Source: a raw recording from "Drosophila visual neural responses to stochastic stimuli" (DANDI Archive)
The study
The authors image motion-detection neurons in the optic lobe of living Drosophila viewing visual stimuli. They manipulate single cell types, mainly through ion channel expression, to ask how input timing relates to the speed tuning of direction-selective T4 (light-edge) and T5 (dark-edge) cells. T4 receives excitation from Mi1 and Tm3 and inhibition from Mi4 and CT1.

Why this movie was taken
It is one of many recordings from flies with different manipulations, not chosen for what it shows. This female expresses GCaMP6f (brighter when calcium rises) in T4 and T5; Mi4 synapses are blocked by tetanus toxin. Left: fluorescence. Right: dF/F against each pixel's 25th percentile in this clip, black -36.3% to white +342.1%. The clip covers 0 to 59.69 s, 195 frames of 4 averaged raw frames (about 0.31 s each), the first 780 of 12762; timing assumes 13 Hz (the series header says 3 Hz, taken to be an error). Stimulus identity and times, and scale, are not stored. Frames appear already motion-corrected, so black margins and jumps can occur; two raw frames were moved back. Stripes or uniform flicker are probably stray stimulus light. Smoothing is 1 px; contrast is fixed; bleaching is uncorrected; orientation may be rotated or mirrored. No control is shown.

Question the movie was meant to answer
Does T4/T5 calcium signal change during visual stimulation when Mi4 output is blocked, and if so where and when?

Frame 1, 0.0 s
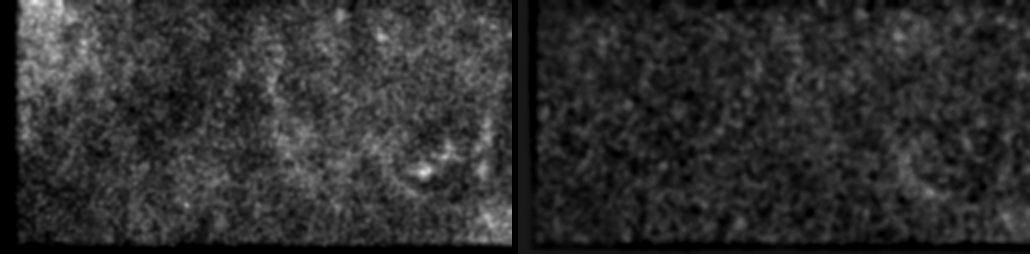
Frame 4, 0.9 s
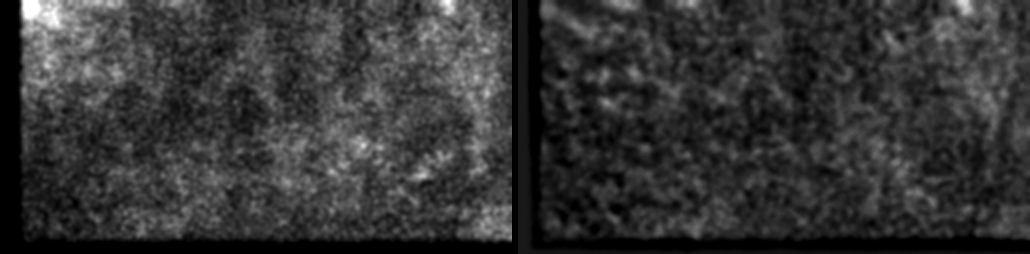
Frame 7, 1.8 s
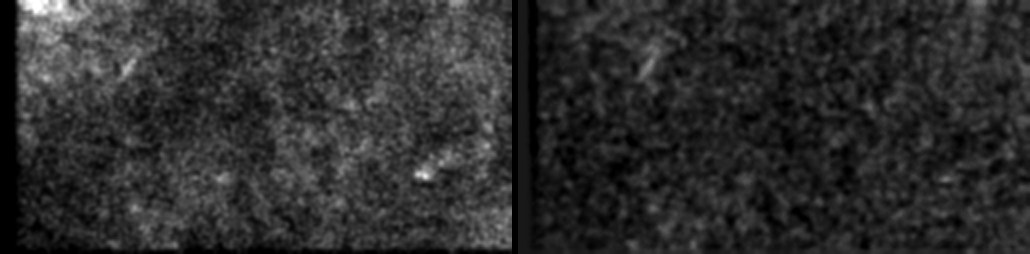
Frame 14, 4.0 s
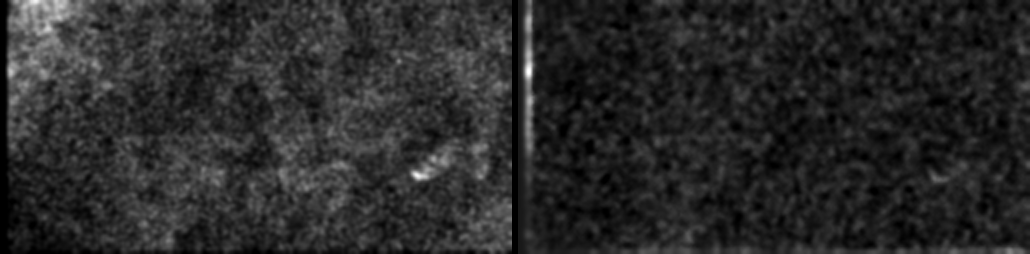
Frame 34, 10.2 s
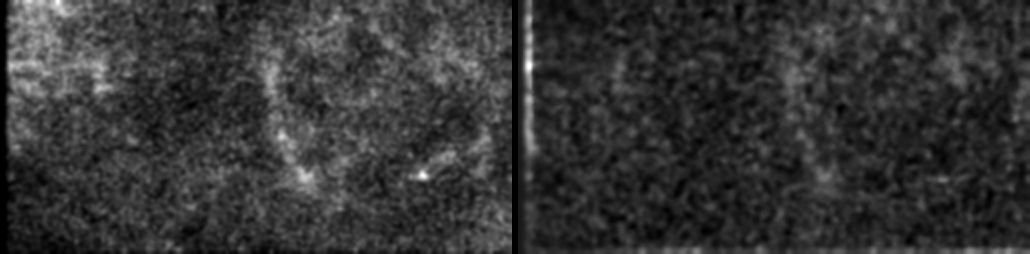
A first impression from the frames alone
The record appears to repeat about every 25 s, so the clip probably holds two full stimulus cycles and the start of a third. The notes list episodes but not this regularity. Common level rises at 8.0, about 32.6-33.5 and 57.5 s. Mid-neuropil flashes come at 24.0 and 49.2 s. Quiet spans are 3.7-7.4, 28-32.3 and 50.5-57 s. The corner is raised at 12.0-13.5 and 36.9-37.8 s, and more weakly at 17.2-17.8 and 42.2-42.8 s. The far-side group is raised at 10.8-12.0, 33.5-36 and 59.7 s. Most intervals are 24-26 s. Inference: a lit phase of about 16 s alternates with a darker one of about 8 s, so stimulus timing may be recoverable although it is not stored. With only about 2.4 cycles and flexible event choice, chance is not excluded.

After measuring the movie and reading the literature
Brain recording repeats roughly every 25 seconds
The brightness of this fly brain recording rises and falls about every 25 seconds in step with five of five recordings from other flies, probably because display light leaks into the detector on a shared schedule, while only one of four tissue patches checked shows a convincing response of its own at a fixed point in that cycle.

T4 and T5 cells report moving light and dark edges. When stimulus times are not stored, calcium changes in them are hard to interpret. The first reader proposed that this Mi4-blocked recording repeats about every 25 s.

The limits come first. Only 60 s of the recording was supplied, about 2.4 cycles, so the decisive test on all frames could not be run. The source paper could not be opened. This movie's field median alone does not beat phase-randomised traces (p = 0.105).

Other flies rescue the common cycle. The level jumps at 8.0, 33.5 and 57.5 s and at 24.0 and 49.2 s. Five of five other movies are synchronous with it (r = 0.49 to 0.74; phase-randomised p at most 0.018). Three of five have a significant cycle of their own; 2675 and 2427 do not.

Much of this cycle is probably display light. In both movies where I could measure tissue-free image, that empty area cycles, at 25.2 and 24.6 s, and the main movie follows both traces (p about 0.003). Here the change is additive, not scaled to baseline brightness. In 2675 and 3163 bright pixels change more, so calcium may add there. The guess of 16 s lit and 8 s dark fits the ramp feet; at half height it is nearer 12 and 14 s.

Local calcium is a narrower claim. Of the three regions the reader named, one repeats beyond the common level: the upper right (r = 0.68, p < 1/4000). A 144-block search finds its maximum there (family-wise p < 1/1000) and control lags do not pass. Neighbours on the same scan lines do not repeat (p = 0.43). It fires at the same point in 3 of 3 cycles, plus once unmatched at the start. Yet removing either main burst raises p to about 0.1, and the two burst maps only partly agree (r = 0.44). The corner (p = 0.09-0.12) and mid-neuropil (p = 0.60-0.93) fail. A fibre passes, but I chose it afterwards. In other movies, local locking specific to this lag appears in 1 of 5 (2427).

I conclude that these six recordings share a schedule of about 24-25 s (95%), that stray light sets most of this movie's common level (80%), and that one patch adds phase-locked calcium (70%). Stimulus identity, sweeping edges, strict periodicity (intervals 23.3-25.9 s) and the 13 Hz rate are untested. Repeated stimuli (PMC8371135) and light bleed-through (PMC7515906) are ordinary. What remains is a practical clock for archived files, and nothing about what Mi4 block changes.

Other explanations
1. Chance in a short record with freely chosen events: for, p = 0.105 in this movie's median and only 2.4 cycles. Against, synchrony in 5 of 5 flies and in tissue-free areas. 3% for the common cycle; about 70% for corner and mid-neuropil intervals; 20% for the upper right, whose p rises to about 0.1 when either main burst is removed.
2. In-plane movement or focus: for, black margins move, depth movement cannot be measured, and the two upper-right burst maps differ (r = 0.44). Against, residual shifts are sub-pixel and unrelated to level. 2% for the common cycle; 10% for the upper right.
3. Common level is whole-field calcium or neuropil glow: for, brighter pixels change more in 2675 and 3163 (correlation 0.84 and 0.55), so calcium may add there. Against, tissue-free areas and additivity in the main movie. 20% as the main cause here.
4. Light alone explains the upper right: for, light could be uneven. Against, neighbours on the same scan lines do not repeat (p = 0.43) and regressing out rows and empty-corner light leaves r = 0.62. 5%.
5. Intrinsic slow rhythm: against, synchrony across flies from the first frame. 1%.

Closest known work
Nearest opened: PMC8371135 (passages). Same: two-photon imaging in the fly visual system, repeated stimuli, responders chosen by repeatability, signals aligned to known stimulus times. Different: times known; not T4/T5 with Mi4 blocked; no timing recovered from leaked light in the passages read.
PMC7515906 (passages). Same: visual stimulus light bleeds into two-photon detectors and must be filtered. Different: other set-up, colour stimuli; leak not used as a clock in the passages read.
PMC13211874 (passages). Same: T4/T5 calcium imaging with inhibitory neurons (C2/C3) blocked. Different: not Mi4, no such schedule.
PMC9474608 (source): not openable, nothing compared.
Left as new: only the approximate schedule of these six archived clips and its use as a clock.

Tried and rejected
Whole-field pattern recurrence: best lag 24.62 s, rank 1 of 80, but phase randomisation gave p = 0.115 and injected repeats up to 3 s.d. in 60 blocks reached only rank 16, so it is uninformative and not used. Mean blockwise autocorrelation p = 0.19. Pattern recurrence in other movies: near 24 s in 2515, 3163 and 2427, not in 3361 or 2675. Motion and margin width as causes: rejected. Folding all 12762 frames: not possible, 780 supplied. Ten searches found neither the source nor a published use of leaked light as a clock.
EXCERPTING AND PROCESSING. The 60 s excerpt is the main weakness: it leaves 2.4 cycles. Averaging 4 frames (0.31 s) and 1 px smoothing cannot make a 25 s cycle. Motion correction and its black margins were tested and are unrelated to level. I used the fluorescence panel, not dF/F, so the baseline choice cannot create it. Fixed contrast clips the brightest pixels, mainly the corner, and may flatten it.

